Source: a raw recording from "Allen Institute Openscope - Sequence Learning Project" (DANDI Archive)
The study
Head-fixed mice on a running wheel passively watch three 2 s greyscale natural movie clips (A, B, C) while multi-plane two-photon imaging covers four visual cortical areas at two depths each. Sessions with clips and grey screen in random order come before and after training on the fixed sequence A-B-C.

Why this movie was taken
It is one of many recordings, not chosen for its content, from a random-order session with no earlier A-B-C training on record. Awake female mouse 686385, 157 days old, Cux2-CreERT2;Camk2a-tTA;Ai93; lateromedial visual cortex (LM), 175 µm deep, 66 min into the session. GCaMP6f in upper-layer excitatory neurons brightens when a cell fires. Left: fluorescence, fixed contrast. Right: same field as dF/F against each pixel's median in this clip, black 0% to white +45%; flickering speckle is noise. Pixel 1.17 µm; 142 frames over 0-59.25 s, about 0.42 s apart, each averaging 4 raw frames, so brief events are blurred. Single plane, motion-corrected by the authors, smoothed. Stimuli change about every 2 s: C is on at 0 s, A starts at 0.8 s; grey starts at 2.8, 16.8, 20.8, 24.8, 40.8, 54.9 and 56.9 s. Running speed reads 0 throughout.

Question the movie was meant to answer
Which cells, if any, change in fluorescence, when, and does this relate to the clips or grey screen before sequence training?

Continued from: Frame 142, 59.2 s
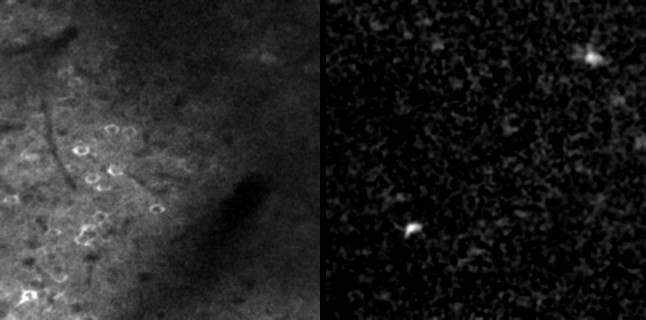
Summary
Excitatory layer 2/3 neurons in LM receive visual input largely through V1. Spikes let calcium in, and GCaMP6f brightens and fades over hundreds of milliseconds. Here firing was sparse, with a few cells active at a time and usually different ones. The clear exception is a pair of somata in the shaded tissue, about 80 µm apart, that fired early in every complete showing of C (from 13.0, 23.1, 27.3, 29.0, 37.0, 43.3, 45.4 and 51.3 s), strongest within about 0.7 s of onset and faded well before C ended. Most other cells fired once or a few times, in any clip and in grey (for example 7.6, 21.4, 35.7, 56.7 and 58.0 s). Brief group events came early in A (15.1, 19.3 s). Bright rings and vessels kept their place and strength during them, so joint firing is likelier than tissue movement.

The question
Yes, for a few cells. The pair's farther soma answered all eight complete C clips and none of the ten A, four B or seven grey periods; chance would sort them so perfectly less than once in a million, and the result survives allowing for about 90 active sites examined. It was starting to rise again in a ninth C at 59.2 s. The nearer soma also answered all eight but fired once at an A change (10.9 s) and twice early in grey (25.2, 41.2 s), so it is less selective. Both responses exist before any A-B-C training. In a recording of the same field a week later, after training, somata at the same two places again respond mainly to C. For most other cells, no clip or grey preference can be shown from one minute. Grey neither silenced the layer nor drove one consistent set of cells.

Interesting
First, the C pair has similar preference but independent strength: which soma was stronger varied, and their sizes across the eight Cs were nearly uncorrelated. Shared visual features with separate trial-to-trial gain could explain it (moderate confidence). Receptive-field mapping and showing pieces of C would find the frames that drive them.

Second, neuropil averaged nearly 2% lower in grey than in clips, a small but consistent difference, yet it also dipped within clips (12.2, 31.9, 46.2 s). In V1, neuropil follows visual stimuli more reliably than neighbouring somata but also fluctuates independently of the stimulus [PMC5519560]. Visual drive plus brain state is my reading (moderate confidence); pupil tracking and a calcium-independent red label would help separate these from focus drift.

Third, processes lit up with somata at 31.9, 35.7, 47.1, 52.5 and 53.8 s, probably dendrites carrying calcium from back-spreading spikes (moderate confidence). Fast imaging of soma and dendrite across several depths would show whether calcium enters both together.

